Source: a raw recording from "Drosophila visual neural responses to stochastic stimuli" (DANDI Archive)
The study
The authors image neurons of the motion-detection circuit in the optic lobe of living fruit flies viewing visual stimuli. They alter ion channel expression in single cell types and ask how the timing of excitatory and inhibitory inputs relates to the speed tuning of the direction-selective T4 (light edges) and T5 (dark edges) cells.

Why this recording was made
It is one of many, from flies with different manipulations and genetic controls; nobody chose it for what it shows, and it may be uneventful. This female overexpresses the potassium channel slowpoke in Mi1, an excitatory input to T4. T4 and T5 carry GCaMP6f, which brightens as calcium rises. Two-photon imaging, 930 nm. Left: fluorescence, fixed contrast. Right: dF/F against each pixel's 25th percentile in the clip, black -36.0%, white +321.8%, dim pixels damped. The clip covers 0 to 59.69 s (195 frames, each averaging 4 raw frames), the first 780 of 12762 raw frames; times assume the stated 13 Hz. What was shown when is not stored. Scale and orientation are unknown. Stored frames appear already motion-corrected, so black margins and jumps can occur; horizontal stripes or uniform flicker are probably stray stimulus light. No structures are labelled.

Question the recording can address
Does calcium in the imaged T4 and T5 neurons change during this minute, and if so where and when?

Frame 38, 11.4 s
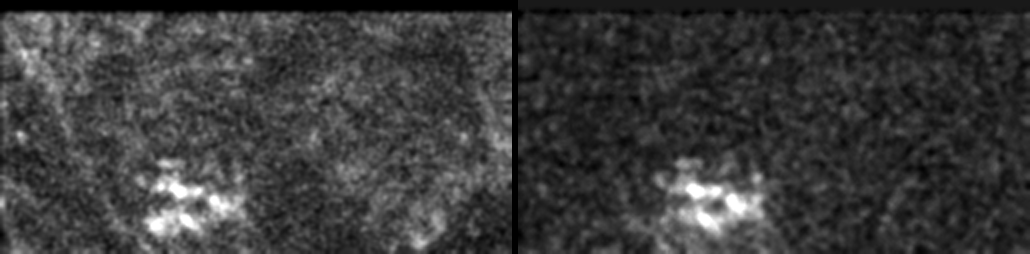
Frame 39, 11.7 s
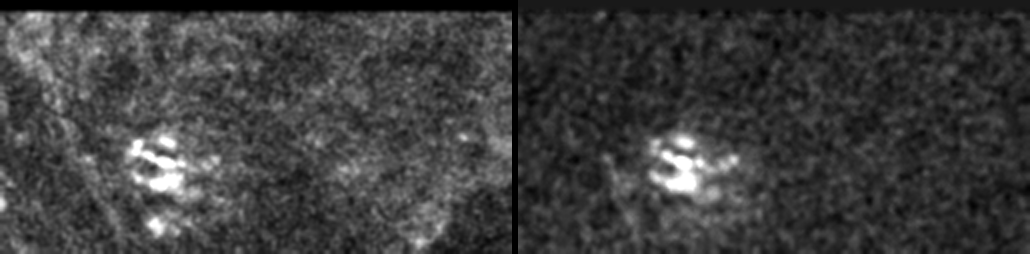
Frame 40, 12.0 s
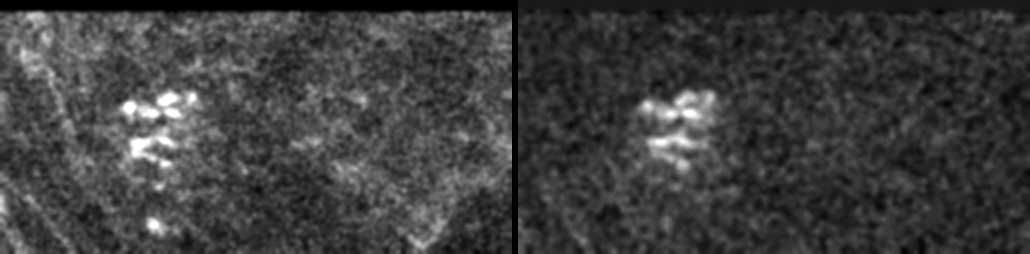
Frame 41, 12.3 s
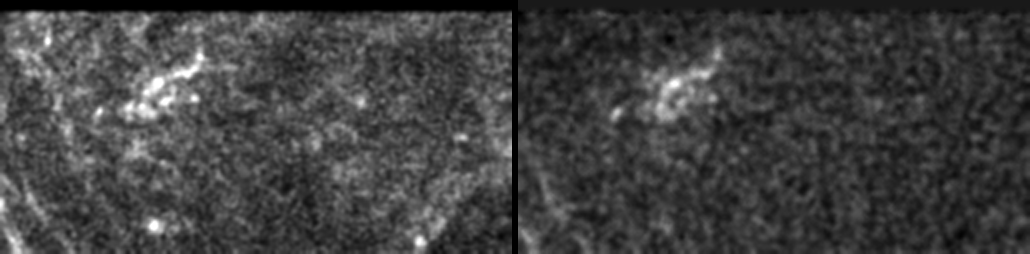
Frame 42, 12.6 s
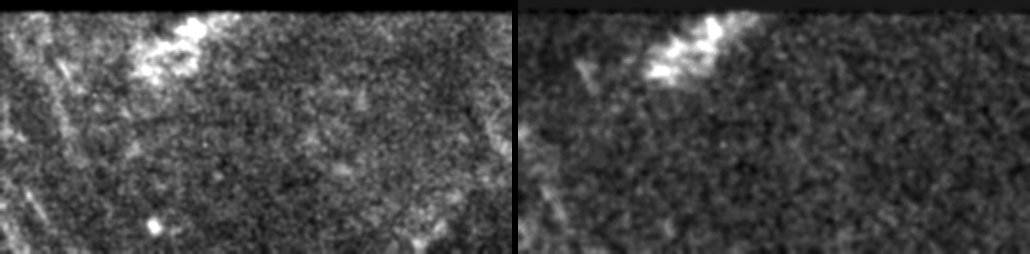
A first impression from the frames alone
Stray light acts as an edge-position clock and places forward and reverse waves on the same part of the screen. Seen, using times in the notes: the background starts to change at about 8.5, 20.5, 32.8, 44.6 and 56.5 s, close to every 12 s, and each ramp takes roughly 5-6 s. Forward waves start about 2.6 s after ramp onset (11.1, 23.1 and 59.1 s). The reversed third wave starts about 0.4 s after onset and ends about halfway through its ramp. Inference: if an edge sweeps the screen during each ramp, wave one occupies roughly the second half of a sweep and wave three roughly the first half of the opposite sweep, which is the same visual region crossed in reverse. This independently supports a stimulus moving back and forth over one retinotopic patch, although no stimulus was stored.

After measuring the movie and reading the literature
Stray screen light times back-and-forth visual responses
Leaked screen light brightens and dims on one schedule in six flies, and in four of them places that respond early in one brightening ramp respond late in the next, as expected if a light edge crosses the same scene in opposite directions.

Stated first, what could not be shown. The source paper could not be opened, no stimulus log exists, and the darkening ramps gave no evidence of mirrored sweeps in any of six movies. The claim kept is therefore about light-edge sweeps only: response order is mirrored between the two brightening ramps in four of six flies.

The leaked light is real. In a tissue-free corner the background steps between two levels, about 30 times frame noise apart, with ramps beginning at 8.4, 20.3, 32.5 and 44.8 s and lasting about 5 s. All six flies follow the schedule, two weakly. The ramps alternate up and down, which the first reader did not state. Strong waves at 11.1 and 33.2 s, and the start of another at 59.4 s, belong to brightening; faint ones at 23.4 and 46.2 s belong to darkening.

In the main movie, 73 places answered both brightening ramps. Early ones became late ones: r = -0.97, holding under resampling of whole image tiles (-0.98 to -0.94), and without background subtraction. The two times add to 46.53 s with an interquartile range of 0.18 s. Quiet windows treated identically gave r = 0.24 and a range of 3.0 s. Flies 2544, 2694 (a control) and 2221 mirror too. Flies 2386 and 3382 (a control) do not reach significance, although their centroids reverse. A 47.98 s repeat is measured in two flies.

Several measurements limit the reading. Slopes depart from -1 in main, 2544 and 2221. Sums differ between flies (45.3, 46.5 in three, 46.9, 47.0 s), implying delays of about -0.3 to +0.5 s, one impossible; the clock is good to about a tenth of a sweep. Forward and time-reversed ramp shapes fit equally well, so light alone gives neither direction nor exact position. Wave three begins about 0.7 s, not 0.4 s, after its ramp.

Could processing have made it? The four-frame averaging limits timing to 0.31 s, below the two-second span of the mirrored times. The single plane hides depth, and the one-minute excerpt contains only one opposed pair of brightening sweeps per fly. Stored motion correction cannot reorder local responses. Gamma was undone and the left fluorescence panel, not the dF/F panel, was used.

Cause is inferred: opposed edges crossing a retinotopic map. Edge position mapping with delay correction is established (PMC8769539). What is left is recovering the lost timing of these archive files, useful for annotation rather than new biology.

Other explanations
(1) Stray light itself reveals edge position and direction: not supported. Translated and time-reversed ramp shapes fit almost equally (brightening rms 0.063 vs 0.057; darkening 0.058 vs 0.051). It gives timing and polarity only. About 5%. (2) Full-field slow brightening without an edge: the same ramps, but no reason for the order of responding places to reverse between two ramps of the same polarity. About 3%; 2386 and 3382, without significant mirroring, do not by themselves exclude it. (3) Background is out-of-focus calcium: plateaus last about 6 s, occur outside tissue and at shared times in six flies; calcium does contaminate some ramp shapes. About 2%. (4) Mirror correlation made by background subtraction or peak picking: excluded by the unsubtracted analysis and quiet-window null. (5) Different T4 subtypes with offset fields in each direction: cannot be separated here and may explain slopes away from -1. (6) Spontaneous waves, motion or splicing: under 2%, given timing shared across flies.

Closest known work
Nearest opened: PMC8769539: T4/T5 GCaMP6f, full-contrast light and dark edges across the whole screen at 20 deg/s in four or eight directions, receptive-field centres back-projected from response times with a 9.6 deg delay correction. Same cells and principle; it uses a known stimulus, where here the schedule is inferred from leaked light. Left as new: only the recovery of timing and polarity for these archived files. PMC13211874 (opened): T4/T5 recordings start with light and dark edges in four directions; no stray-light clock in the passages read. PMC5582866 (abstract only): T4 light, T5 dark, four subtypes. PMC7899518 (abstract only): removes stray light rather than using it.

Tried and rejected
Direction from ramp shape: failed. Trapezoid fits in tissue masks: onset spacings irregular, 11.4-12.6 s, calcium-contaminated. Darkening-ramp mirror test: not significant in the main movie, positive but uninformative in 2544 and 2221, too few blocks in the rest. Theil slope -0.48 in main: diluted by timing noise, replaced by total least squares. Individual-block permutation test ignored spatial dependence; replaced by tile bootstrap. 2221 first judged untestable at the stricter threshold; it mirrors at threshold 6. Lower threshold weakens 2544 to r -0.40 (-0.89 to -0.05). Corner boxes in 2544, 3382, 2694 and 2221 too noisy or contaminated for shape fits.

